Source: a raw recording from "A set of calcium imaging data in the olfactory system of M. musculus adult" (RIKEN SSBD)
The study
In vivo two-photon GCaMP imaging of the adult mouse olfactory system, from sensory neurons to mitral/tufted cells, comparing activity during different nasal airflows and during odors at several dilutions.

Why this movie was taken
It is one recording of a series pairing continuous with periodic airflow (one artificial sniff per 0.6 s) for the same odor. This is the continuous case, with benzaldehyde 1:10000; odor, dilution and airflow are inferred from file labels, and the odor itself may be pulsed. The cells are mitral/tufted cells, probably dendrites in glomeruli (inferred); GCaMP variant and mouse line are not given. Both panels show the same 509 x 24 µm strip (0.66 µm per pixel, enlarged 3x). Top, gray: fluorescence, lightly smoothed. Bottom: dF/F against the 41-46 s mean, 4 µm blur: black no change, red +30%, yellow +80%, white +150% or more, blue -25%, cyan -50%. 188 frames, 0.106 s apart, each the mean of 3 scans, cover 41.0-60.8 s of a 315 s recording. The first of six odor presentations is put at about 48 s, inferred from signals in sampled trials, not recorded. No motion or bleaching correction; detector offset not subtracted.

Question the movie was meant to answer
Does calcium in the strip change around the odor presentation under continuous airflow, and if so where, when and in which direction?

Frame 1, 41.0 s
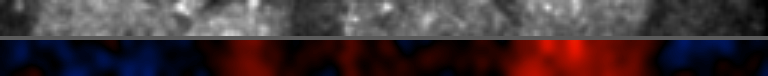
Mitral and tufted cells, the output neurons of the olfactory bulb, report their calcium here through GCaMP. Each normally sends one apical dendrite into a single glomerulus, where it is excited by the axons of sensory neurons sharing one odorant receptor, directly and via external tufted cells. Periglomerular and short-axon cells shape that drive with inhibition, so an odor can raise calcium in some glomeruli and lower it in others. The strip probably crosses several glomeruli: patches of bright, finely textured neuropil, roughly 80 to 170 µm wide, are separated by dim gaps with little labelled dendrite. Mouse glomeruli have a median effective diameter near 78 µm [PMC12686850], so the widest patch may hold two.

The experiment asks how benzaldehyde, expected near 48 s, changes this activity when air flows steadily rather than in sniff-like pulses. In other work, steady or pulsed airflow alone excites sensory axons in about half of glomeruli [PMC13116878], so the pre-odor state need not be silent.

It is not uniform now. One patch about 90 µm wide sits on average 15 to 20% above its own 41-46 s mean, a narrower zone in the widest patch about 5%, and the rest is near or slightly below baseline. These fractions are probably underestimates, most of all in dim tissue, because the detector offset is not subtracted. The confinement to patches suggests ongoing, glomerulus-specific activity, perhaps spontaneous bursting or airflow-driven input; one frame cannot separate these.

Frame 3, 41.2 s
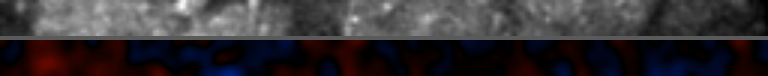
The active glomerular patch is ending its calcium transient: its mitral/tufted dendrites fall from about 17% above baseline through 11% to baseline within 0.2 s. The decline spans the whole patch while the dendritic texture stays in place, so sideways tissue movement is an unlikely cause. Probably a shared burst of excitation stopped, and pumps and exchangers cleared calcium from the dendrites. Such a quick fall suits a fast GCaMP variant, but clearance and indicator unbinding cannot be separated here.

The narrower raised zone in the widest patch also drops back, within one frame. The far end of that same patch, slightly below baseline until now, rises to roughly 5-10% above it over about 60 µm. With only one frame, this could be a new weak event or fluctuation; if it persists, it would support two independently active glomeruli there. These changes precede the expected odor by about 7 s, so they probably belong to ongoing or airflow-driven activity.

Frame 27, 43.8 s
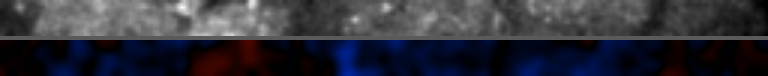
One half of the widest patch loses calcium for about half a second and recovers. Its mitral/tufted dendrites, over about 65 µm beside the dim gap, sit on average 12-15% below baseline from 43.1 to 43.4 s, about 20% in the lowest parts. By 43.8 s they are back slightly above it. The dip stops abruptly partway through the patch and the texture stays in place, so tissue movement is an unlikely cause. Tonic drive to this glomerulus probably paused, through weaker airflow-driven input or local inhibition, and then returned; calcium imaging alone cannot separate these. Before the dip the same half rose briefly by about 10% three times, at 41.3, 41.8 and 42.2 s, so its activity comes in short bursts as well as pauses.

The other half barely takes part. Its weak rise at 41.2 s did not persist, and it is only about 5% up at 42.6 s. This strengthens the case for two glomeruli in the patch. The patch farthest from it rose weakly, by 7-8%, around 43.3 s, while this half dipped, then fell slightly below baseline. All this precedes the expected odor by over 4 s, so decreases of this size also occur without it.

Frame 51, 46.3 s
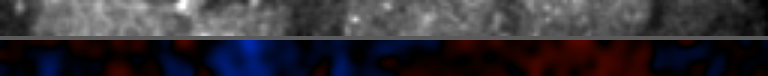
The near half of the widest patch follows its dip with the strongest burst so far. Its mitral/tufted dendrites climb to about 15% above baseline at 43.9 s and about 24% at 44.1 s, with parts above 30%, and are back at baseline by 44.3 s. Coming half a second after a pause, this could be rebound firing or simply returning drive. The far half rises only a few percent and the other patches stay near baseline, so the burst belongs to one glomerulus.

A third territory, the patch between the widest and the farthest ones, then bursts more weakly. Its dendrites rise together from near baseline to about 11-13% above it at 44.6 s, over roughly 100 µm and with sharp borders, and are back by 44.8 s. Filling one patch while its neighbours stay near baseline again fits a burst shared by one glomerulus, probably through common sensory drive and dendritic coupling. A thin strand at that patch's gap-side edge rises on its own to about 15% at 45.1 s, then drops by 45.3 s. It is probably a single dendrite or small bundle, firing partly independently of the rest.

The other glomeruli keep their own timing: the farthest patch goes from about 9% below baseline at 45.1 s to as far above it at 46.2 s, while the near half of the widest patch dips about 12%. Opposite signs argue against a shared brightness or focus change. Because the odor is not expected until about 48 s, this remains background against which a response must be judged.

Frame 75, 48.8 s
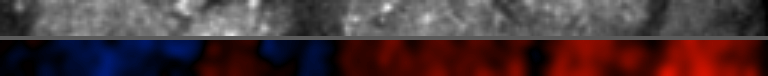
Three neighbouring glomerular territories now gain calcium together, which the background activity did not do in the earlier notes. At 48.7 s all three are still within about 2% of baseline. One frame later, at 48.8 s, the dim neuropil beyond the farthest patch stands on average 18% above it, the farthest patch about 11%, and the patch between it and the widest one about 9%. The rise therefore starts abruptly, within about 0.1 s. That dim end, which I had not counted before, is probably a glomerulus with sparser or weaker labelling, set off by a narrow dark gap; until now it had varied by only a few percent.

The timing fits benzaldehyde reaching sensory neurons after the inferred 48 s onset, with graded input to differently tuned glomeruli. The amplitudes in the two brighter patches resemble earlier spontaneous events, so persistence will be the test.

The widest patch does not join. Its near half keeps swinging, from about 10% above baseline at 46.7 s to about 16% below at 48.5 s, then slightly above; its far half sits about 5% below, too little to claim odor-driven inhibition.

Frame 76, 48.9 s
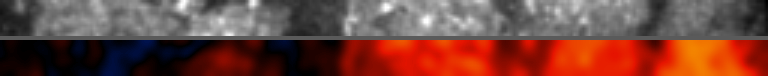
The three neighbouring glomerular territories are now in the steep phase of a shared calcium rise, which makes an odor response much more likely than coincident spontaneous bursts. Within about 0.1 s, mitral/tufted dendrites at the dim end climb from about 18% to 45% above baseline, and the farthest patch from about 11% to 32%, both beyond the earlier background events. The middle patch jumps from about 9% to 29%, reaching 30-40% in its core and less at its gap-side edge. Its drive probably arrived slightly later or crossed threshold later, though a lag of one frame is at the limit of this recording. In other work, odor onsets differ between glomeruli by up to about 150 ms [PMC6397951].

The rise fills each patch and falls off at the gaps between them, as expected if sensory axons excite each glomerulus's dendrites together, with external tufted cells probably amplifying the input. Calcium then likely enters through NMDA receptors and voltage-gated channels.

The widest patch still does not join. Its near half is only about 8% up, within its usual swings, and its far half drifts back toward baseline, which weakens the case for inhibition. Persistence remains untested.

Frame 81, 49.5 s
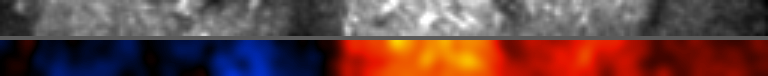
The odor-timed activity now separates by glomerulus. Mitral/tufted dendrites in the middle patch, the last to rise, show the largest fractional change: calcium averages 60-70% above baseline at 49.0-49.2 s and 80-90% in its brightest parts, sags to about 40% at 49.4 s, and is already turning up again, near 47%, by 49.5 s. The farthest patch peaks lower, around 50%, and eases to just under 30%. The dim end, first to rise, is first to fall, from about 47% to 10% by 49.4 s. The unsubtracted detector offset shrinks changes most in dim tissue, so the dim end's peak may be understated.

The middle patch therefore passes the amplitude test and is still raised after about 0.7 s, longer than its 44.6 s burst. Its early peak probably reflects an initial burst followed by adaptation or feedback inhibition from periglomerular cells. The dim end's transient is brief, but it exceeds anything that territory did earlier and coincides with its neighbours.

The widest patch, near baseline at the others' peak, then falls: its near half to about 10% below and its far half about 4% below. This delay suits lateral inhibition through short-axon cells or reduced sensory drive, but earlier dips were as deep, so it must last to be convincing.

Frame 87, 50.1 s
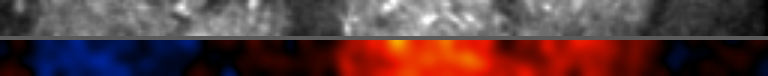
A second wave of calcium runs through several glomeruli, about 0.5-0.6 s after the first peak. Mitral/tufted dendrites in the middle patch climb again to about 70% above baseline at 49.7 s, near 80% in the core, then ease to about 35-40%. The dim end rises with them to roughly 27% and is back near baseline by 50.0 s. This repeat makes coincidental activity less likely there. The farthest patch holds near 30% with only a slight bump until 49.9 s, then slips to about 20%, so its drive is steadier.

The near half of the widest patch now joins, swinging from about 10% below baseline to about 20% above at 49.8 s, then falling; one strand, probably a dendrite, stays raised longest. That weakens my suggestion of lateral inhibition there, although the near half burst as strongly before the odor. The far half stays 4-8% below baseline throughout. The decrease is shallow, but its persistence makes weak inhibition or reduced sensory drive more plausible there, and a shared focus or brightness change is unlikely.

The spacing resembles the 0.6 s artificial sniff, although airflow is labelled continuous; pulsed odor delivery, residual airflow modulation or rhythmic bursting by external tufted cells could explain it, but two peaks do not establish a rhythm.

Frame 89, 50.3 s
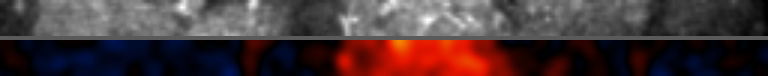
The farthest patch loses its drive while the middle patch keeps its own. Calcium in the farthest patch's mitral/tufted dendrites falls from about 19% above baseline through 12% to near baseline within 0.2 s, across the whole patch, ending a rise of about 1.4 s. Its drive was steadier than its neighbour's but stopped sooner.

The middle patch eases from about 34% to 26% above baseline, with nearly 40% left in the strongest dendritic strands. Since its neighbour clears calcium this quickly, slow GCaMP unbinding alone is unlikely to hold it up. Its sensory input probably continues, relayed partly by external tufted cells; recurrent excitation among these cells appears limited in slices [PMC8664379]. Perhaps its receptor is more sensitive to benzaldehyde, whereas the farthest glomerulus adapts or is inhibited.

The far half of the widest patch recovers from about 8% to 3% below baseline, so any inhibition there is relaxing. The near half and the dim end stay close to baseline.

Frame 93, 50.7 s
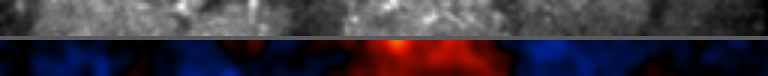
The farthest glomerulus overshoots its recovery: calcium in its mitral/tufted dendrites keeps falling through baseline, to about 8% below it by 50.6-50.7 s and slightly lower on the side facing the middle patch. Calcium can drop below baseline because that reference includes ongoing activity. The odor response may have given way to reduced tonic drive, through adapted sensory input, periglomerular feedback or lateral inhibition from the active neighbour. In other work, suppressed calcium in mitral/tufted dendrites nearly always came with reduced glutamate input [PMC8059884], which favours the sensory side. Bleaching is too gradual for this drop, but a dip of about 9% also occurred before the odor, so duration matters.

The middle patch declines slowly, from about 26% to 16% above baseline, with one strand near its edge still around 35%, probably a dendrite with stronger drive. No third peak appears, which weakens the idea of a regular 0.6 s rhythm. The far half of the widest patch remains a few percent below baseline, as it has since 49.4 s; its near half and the dim end only fluctuate near or slightly below baseline.

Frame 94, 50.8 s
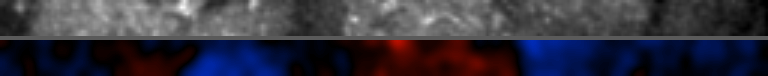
The middle glomerulus now appears to lose much of its remaining drive, about 2 s after its odor-timed rise began. Calcium in its mitral/tufted dendrites drops on average from about 16% to 7% above baseline in one frame, faster than the slow decline before it. The strand near its edge falls too, from about 35% to 17%, so it follows its glomerulus rather than firing independently. Odor input may be ending or adapting, or periglomerular feedback may be cutting release; another rebound remains possible.

The farthest glomerulus stays about 8% below baseline, and about 11% beside the middle patch. Its undershoot persists as that neighbour quiets, so ongoing lateral inhibition from it is less clearly needed; so far it is no deeper or longer than a dip before the odor.

In the widest patch, the near half dips to about 10% below baseline while the far half returns to baseline, with part of it slightly above. The far half's shallow suppression, about 1.4 s long, has therefore lifted. Meanwhile most other areas dim, so a shared brightness loss cannot explain its recovery.

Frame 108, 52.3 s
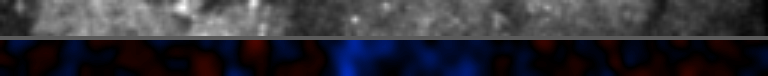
The middle glomerulus outlasts my last reading: after the sharp drop at 50.8 s, its mitral/tufted dendrites hold a weak calcium plateau, mostly 3-9% above baseline, for roughly another second. By 52.0 s the plateau is gone, and by 52.3 s the patch averages about 5% below baseline. The elevation therefore lasted about 3 s, and the dip that follows resembles that of the farthest glomerulus, but later. Each glomerulus may follow its own excitation with feedback inhibition or reduced sensory drive, though this dip is only a frame or two old and shallow. The dendritic edge beside the wide gap swings from about 10% above baseline at 51.6-51.8 s to about 12% below at 52.3 s, but slight movement may contribute there.

The farthest glomerulus returns to about baseline by 51.2 s, then wavers slightly below it, so its suppression lasted under a second.

In the widest patch both halves dip 8-10% near 51.6 s, but at 52.1-52.2 s the near half bursts to about 10%, and about 15% in its most active part, while the far half falls again, supporting two separately driven glomeruli.

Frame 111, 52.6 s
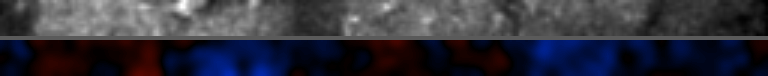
The glomeruli have gone back to small, separately timed swings like those before the odor. The middle glomerulus loses its undershoot almost at once: its mitral/tufted dendrites return from about 5% below baseline to near it by 52.4-52.5 s. Only the edge beside the wide gap recovers later. That dip was therefore too brief and shallow to count as post-odor suppression, and is better read as an ordinary fluctuation.

As it recovers, the farthest glomerulus drops to about 7% below baseline within one frame and stays there to 52.6 s. Lateral inhibition could link the two, but independent pauses in tonic drive fit equally well.

The widest patch splits again at its usual boundary: the near half, after its burst at 52.1-52.2 s, falls to about 8% below baseline while the far half rises about 3-4% above. Such opposite changes, with the texture in place, support the two-glomerulus reading and argue against a shared focus shift.

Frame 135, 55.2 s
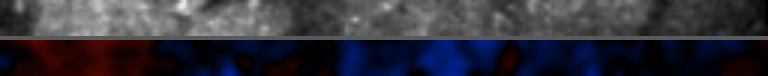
The glomeruli stay in background activity, with no return of the odor response, but two of them now swing in step for a while. In the widest patch's near half and the farthest glomerulus, whose centres lie about 230 µm apart, mitral/tufted dendrites dip about 10% below baseline at 53.5-53.6 s, rise about 3-5% above it at 53.9 s, then fall to 10-13% below at 54.2-54.3 s. This qualifies my last reading of separate timing. Airflow-modulated sensory input or a shared network drive could link them, though a few swings may match by chance. The middle glomerulus between them moves the opposite way at 53.5 and 53.9 s, most clearly along its gap-side edge, so a uniform focus shift is unlikely. At 54.3 s most of the strip dims a little.

The middle glomerulus then stays mostly below baseline, about 7% by 55.2 s. Reduced tonic drive is possible, but uncorrected bleaching could add to it. The far half rises about 4% at 55.2 s up to its usual boundary, again without the near half.

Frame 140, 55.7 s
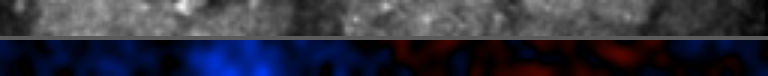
The glomeruli continue their background activity, with drive shifting from the widest patch to its neighbours. In the near half, mitral/tufted dendrites are briefly about 5% above baseline together with the far half at 55.3 s, then fall within one frame and keep slipping, to about 14% below by 55.7 s. The far half declines more slowly, to about 4% below. The near half probably pauses its tonic drive again, since it dipped as deeply before the odor.

The middle and farthest glomeruli do the reverse, rising together from about 7% below baseline to a few percent above near 55.6 s. The near half and farthest glomerulus now move in opposite directions, so their earlier shared swings were probably not a stable coupling. The middle glomerulus's recovery also shows that bleaching cannot by itself explain its low values. Lateral inhibition could link these opposite changes, but they are small and independent fluctuations fit as well. None resembles the odor response.

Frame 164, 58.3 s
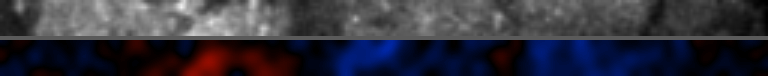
The near half of the widest patch alternates repeated lulls with short returns. Calcium in its mitral/tufted dendrites sits about 10-14% below baseline from 55.7 to 56.0 s, is back near baseline at 56.3 s and 56.8 s with a dip between, and falls to about 14% below at 57.1 s. It then reaches about 6% above baseline at 57.4 s, falls to 12% below by 57.9 s and is up about 7% at 58.3 s, with parts near 15%. These swings resemble its pre-odor activity but ride on a lower average, so tonic drive probably pauses and returns in bursts; release from inhibition would look the same, and bleaching may lower the whole level. The returns are irregular and establish no rhythm.

The far half stays within a few percent of baseline apart from a dip of about 7% at 58.2 s, without following the near half, which again fits two glomeruli.

The farthest glomerulus is up about 5-8% at 56.0-56.5 s and about 9% across the patch at 57.9 s, just as the near half is lowest, then drops to about 7% below baseline at 58.2-58.3 s, while the middle glomerulus's gap-side edge is about 10% below and the near half is active. Lateral inhibition could produce such opposition, but the changes are small enough for independent fluctuations. No glomerulus repeats the odor response.

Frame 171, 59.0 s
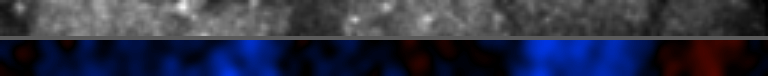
The farthest glomerulus enters its deepest lull so far. Calcium in its mitral/tufted dendrites recovers from about 7% below baseline to baseline by 58.6 s, then falls over the next 0.4 s to about 15% below on average, across the whole patch. Tonic drive has probably paused, letting the dendrites clear calcium. Local inhibition would look the same. The middle glomerulus, meanwhile, returns to baseline and the dim end is weakly raised, about 5%, at 58.6 and 59.0 s, so a shared focus loss or bleaching is unlikely. At about 10 s after the odor-timed rise, and after a recovery, this dip is hard to call odor-driven suppression.

The near half of the widest patch ends its burst within one frame, dips about 12% below baseline at 58.5 s, recovers to baseline and dips again, to about 10% below, by 59.0 s. The far half is a few percent up at 58.4 s as the near half falls, again fitting two glomeruli, but both later sink together.

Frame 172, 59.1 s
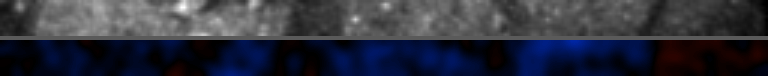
The farthest glomerulus begins to come out of its lull. Calcium in its mitral/tufted dendrites rises within one frame from about 15% below baseline to roughly 6% below, slightly nearer baseline on the side toward the dim end, while the part facing the middle glomerulus stays lowest. Tonic drive or release from local inhibition is probably returning. A step this small could still be a fluctuation, so it needs to persist.

The middle glomerulus moves the other way, from near baseline to about 5% below across most of its width, while the near half of the widest patch partly recovers from its dip to about 4% below. The dim end stays weakly raised, though less than before. Such mixed directions argue against a shared brightness change. They fit separately driven glomeruli; lateral inhibition between the middle and farthest ones is possible but not needed. Nothing here resembles the odor response.

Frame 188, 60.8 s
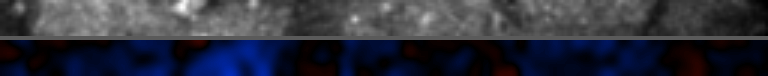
The farthest glomerulus leaves its lull at once, pauses again and then returns. Calcium in its mitral/tufted dendrites is about 6% above baseline at 59.2 s, falls to about 11% below at 59.7-59.8 s, then stands 8-9% above baseline at 60.3-60.4 s, before falling slightly below by 60.8 s. Tonic drive probably came and went in short bursts; release from local inhibition would look the same. The middle glomerulus slips to about 7% below baseline at 59.5 s and recovers by 60.0 s, when only its gap-side edge is raised, by about 7%, where slight movement may contribute.

The far half of the widest patch stays near baseline, raised only locally at 59.6 s, while the near half is mostly lower, again fitting two glomeruli. The near half ends about 9% below baseline.

About 12 s after the odor-timed rise, activity remains small and glomerulus-specific. The clearest response was therefore the transient increase in three glomeruli, longest in the middle one; the far half's shallow decrease around 49.4-50.7 s outlasted any other there, but odor-driven inhibition remains unproven in this single presentation.

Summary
Mitral and tufted cell dendrites collect odor input in glomeruli. In other work, each glomerulus receives sensory axons sharing one receptor, and local interneurons shape that drive by inhibition. GCaMP here reports the resulting dendritic calcium. The strip probably crosses five glomeruli, two of them within the widest patch.

From 41 to 48 s, single glomeruli burst 10-25% above baseline, most strongly the near half of the widest patch at 44.1 s, or dipped up to about 16% below, mostly independently; these were probably spontaneous or airflow-driven. From 48.8 s the dim end, farthest and middle glomeruli rose together, probably driven by benzaldehyde. The middle one averaged about 70% (80-90% in its brightest parts) at 49.0-49.2 s, sagged to 40%, rose again to about 70% at 49.7 s and stayed weakly raised until about 52 s. The dim end fell by 49.4 s and rose again briefly. The farthest glomerulus peaked near 50%, returned to baseline by 50.3 s and undershot by about 8% for under a second. The widest patch showed no clear increase; its far half sat about 4% below baseline from 49.4 to 50.7 s. Small, glomerulus-specific swings then continued to 60.8 s.

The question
Yes for an increase, only tentatively for a decrease. Three neighbouring glomeruli increase from 48.8 s, and by 50.7 s only the middle one remains raised. Their joint rise, their amplitudes and the middle one's duration exceed all pre-odor activity, including the 24% burst at 44.1 s. The matched periodic-airflow recording of the same strip shows the middle and farthest glomeruli rising at the same time, to about 120% and 104%, so a stimulus-locked response is likely. The dim end follows artificial sniffs there, and its odor-time peak stands out less. The farthest glomerulus's undershoot is no deeper than dips seen without odor. The far half's decrease is shallow but, at about 1.4 s, lasts nearly three times longer than any other dip there; under periodic airflow its sniff-linked peaks nearly vanish for the same second or so. Weak odor-linked suppression there is therefore plausible, through inhibition or reduced sensory drive. Odor onset is inferred, there is no blank, and each airflow has one presentation here, so neither odor causation nor an airflow effect on response size is established. Fractions are not offset-corrected, so ranking the dim end against brighter glomeruli is unsafe.

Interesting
1. The dim end was the first to rise and to fall, while the middle one responded longest. Glomeruli may carry odor information in timing, through receptor affinity, adaptation or feedback inhibition. Confidence is low for the rise order, which spans about one frame, moderate for the duration order, low for the cause. Test: repeat the presentations and dilutions at higher frame rate with recorded valve timing, and image sensory axons alongside the dendrites.

2. The middle glomerulus and dim end peaked twice, about 0.5-0.6 s apart, despite airflow labelled continuous. Ongoing activity lacks the strong 0.6 s rhythm seen under periodic airflow, yet the middle glomerulus's two peaks come at nearly the same times in both recordings. This favours something tied to odor delivery, such as pulsed odor or residual airflow modulation, over free-running external tufted cell bursting. Confidence is low, because no third peak came. Test: record odor concentration, airflow and respiration, align trials, and block local excitation.

3. The widest patch's halves often moved independently across a constant boundary, suggesting two adjoining glomeruli with separate drive; under periodic airflow the same boundary separates halves with different amplitude and sniff phase. Confidence is fairly high for separate activity, moderate for anatomy. Test: map both halves with an odor panel, trace their boundary in a z-stack, and block the nostril to see whether ongoing swings need airflow.

